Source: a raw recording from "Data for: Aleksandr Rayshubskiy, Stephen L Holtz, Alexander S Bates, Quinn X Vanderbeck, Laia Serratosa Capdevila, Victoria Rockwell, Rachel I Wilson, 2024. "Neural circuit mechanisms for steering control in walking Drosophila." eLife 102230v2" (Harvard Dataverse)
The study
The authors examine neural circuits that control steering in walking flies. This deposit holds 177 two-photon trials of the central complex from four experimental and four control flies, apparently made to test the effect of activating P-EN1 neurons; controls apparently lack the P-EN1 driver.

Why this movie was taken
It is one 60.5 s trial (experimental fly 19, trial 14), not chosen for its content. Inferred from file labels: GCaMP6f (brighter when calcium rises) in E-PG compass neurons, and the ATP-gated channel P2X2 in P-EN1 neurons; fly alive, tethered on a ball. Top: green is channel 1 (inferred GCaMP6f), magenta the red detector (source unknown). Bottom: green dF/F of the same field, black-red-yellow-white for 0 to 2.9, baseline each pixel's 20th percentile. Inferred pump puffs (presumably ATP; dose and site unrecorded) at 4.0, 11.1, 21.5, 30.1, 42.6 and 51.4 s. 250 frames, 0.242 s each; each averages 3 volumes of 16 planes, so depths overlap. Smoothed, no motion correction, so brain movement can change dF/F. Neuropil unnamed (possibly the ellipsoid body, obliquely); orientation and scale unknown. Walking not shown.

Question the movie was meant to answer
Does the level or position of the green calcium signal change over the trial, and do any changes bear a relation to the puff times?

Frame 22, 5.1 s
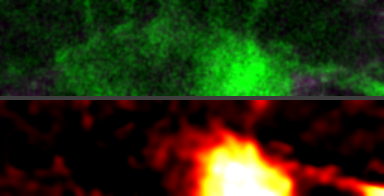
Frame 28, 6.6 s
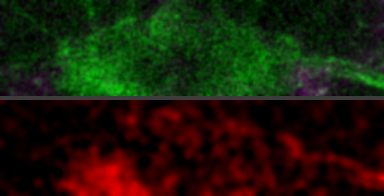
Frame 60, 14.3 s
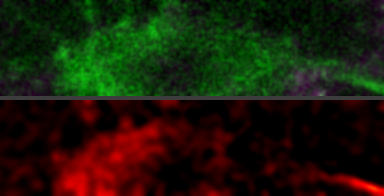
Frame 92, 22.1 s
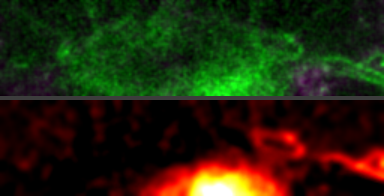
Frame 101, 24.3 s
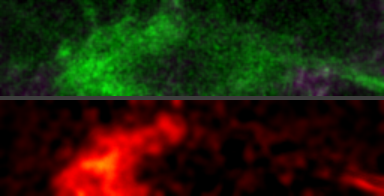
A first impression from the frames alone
Each puff brings the E-PG bump to the lower right sector, whatever its starting position. Seen: before the puffs the bump was on the upper arc moving to the lower left (4.0 s), left flank (11.1 s), weak lower left (21.5 s), left flank climbing (30.1 s), upper arc to left flank (42.6 s) and weak left (51.4 s). Each time, strong calcium stood on the lower right within about a second, and opposite wedges fell near baseline. Known: P-EN cells project back to the ring with an angular offset, so uniform bilateral drive should not favour one place, while one-sided or local drive should rotate or attract the bump. Inference: a limited set of P2X2-bearing cells near the pipette may impose a target location rather than a fixed rotation. All starts were on the left half or upper arc, so a rotation of variable size is not excluded.

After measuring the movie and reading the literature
Each puff sends the compass signal one way
After all six drug puffs in this recording (presumably ATP), the fly's internal compass signal appeared in the same lower right part of the ring, a tendency that the authors already state in their Methods.

The fly's compass neurons carry one bump of activity round a ring. In this trial, 6 of 6 puffs were followed within about a second by strong calcium in the lower right of the visible ring and loss of the old bump. The lower-right sector rose by 1.15-2.42 dF/F (mean 1.96); time-shifted puff trains gave 0.37, and none of 238 matched. Each puff also exceeded the 95th percentile of puff-free windows.

The untested part comes first. The cells thought to be driven, P-EN1, were not imaged, and the pipette position of each fly is not recorded, so the cause at cell level is inferred. Whether the landing is independent of start was not properly tested either: of 11 clear starts in four movies, 10 lie on the left or top (105-174 deg) and one at the target.

The result repeats on average in three other trials from three flies, but singly in 11 of 14 puffs. Three of six in the second fly 19 trial do not stand out from puff-free windows. One control movie gave 0 of 8, and its bump is dim. The no-puff trial is unreadable.

Could processing have made this? The field cuts off the lower arc, so landing angles are pressed towards one value; this could produce a flat slope (here -0.06), but not the appearance of signal after the puff. Brain movement reaches 9 px, yet puffs with almost no shift respond fully and uncorrected traces give the same onsets. Averaging 16 planes and three volumes blurs depth and timing, so at 0.24 s per frame I cannot settle whether the bump jumps or travels along the lower arc.

A fixed target is my preferred reading, at about 75%. Two cases bear on it directly: in fly 22 at 42.4 s and in fly 19 trial 9 at 14.1 s the bump was already at the bottom or lower right and stayed there. A variable rotation is not excluded. Against exclusivity, 6 of 11 lower-right onsets in the main movie do not follow a puff, and the landing is short: by 2.3 s the visible signal was back on the left after 5 of 6 puffs. The paper describes returns driven by compensatory turns, but walking is not shown here.

The source paper, PMC12279373, already says that the bump 'tended to jump to the same location in every trial' and that ATP was timed by hand for large jumps, with the pipette near glomerulus 4. That explains the clustered starts. What is left as new is only the per-puff numbers. The first reader's observation is right; the mechanism is plausible, partly supported, and ordinary for this experiment.

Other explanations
1. Rotation from the old position: about 15%. A variable one is not excluded. A fixed one is disfavoured by starts of 105-171 deg landing in one sector and by two at-target cases, but landing angles are compressed by the field edge. In fly19 the lower arc often brightens before the lower right, which would suit travel from the left along the ring; it does not separate travel to a target from rotation.
2. Experimenter selection: real, not exclusive. Puffs were timed by hand for large jumps, which explains the clustered starts and weakens any slope test.
3. Brain movement, focus or depth averaging: about 3%. Responses are full with 1 px or less of shift, and fly17 moves at most 1 px vertically. Movement may alter sizes after 4.0 and 42.6 s.
4. Nonspecific puff, pressure or ATP effect: about 5%. Against: the paper's control group; my control movie is weak.
5. Spontaneous drift: under 2% for the whole series, but possible for single puffs in fly19_trial09, where 3 of 6 do not stand out.

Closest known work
PMC12279373, opened: nearest; same experiment, same statement. Left as new: only per-puff numbers from four movies.
PMC9286743, opened: model paper describing Kim et al. 2017, where local optogenetic stimulation of E-PG cells makes the bump jump to, and stay at, the stimulated place. Same: attraction to a place. Differs: E-PG stimulated directly, and the bump stays, whereas here it leaves within seconds.
PMC7419142, opened: fly ring model with abrupt jumps; cites P-EN cells shifting the heading signal.
PMC5440168, opened: P-EN activation excites E-PG cells ex vivo; no location result in the passages read.
PMC10881393, opened: nothing relevant in the passages read.
Green et al. 2017 and 2019 (2019 is the method's origin cited by the source; 2017 is known to me): two ids tried from memory were not in the open collection; not read.

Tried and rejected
In my first draft I counted all 14 puffs in other movies as positive and four at-target starts; a check (pre-puff window moved off the puff frame, single-puff null) reduced these to 11 of 14 and two visible cases, and frames in a check showed no clear bump before the 28.2 s puff in fly22. Starts listed in checks for fly17 at 4.8 s and fly22 at 9.0 s are noise (peak 0.12 and 0.08) and are no longer used. Subpixel registration failed, replaced. Movement as the cause rejected. fly19_trial11 as control: corrupted. Slope near 0 as proof of a target: rejected as weak. One exact landing wedge: not supported. Searches for the original P-EN/ATP papers found nothing usable.

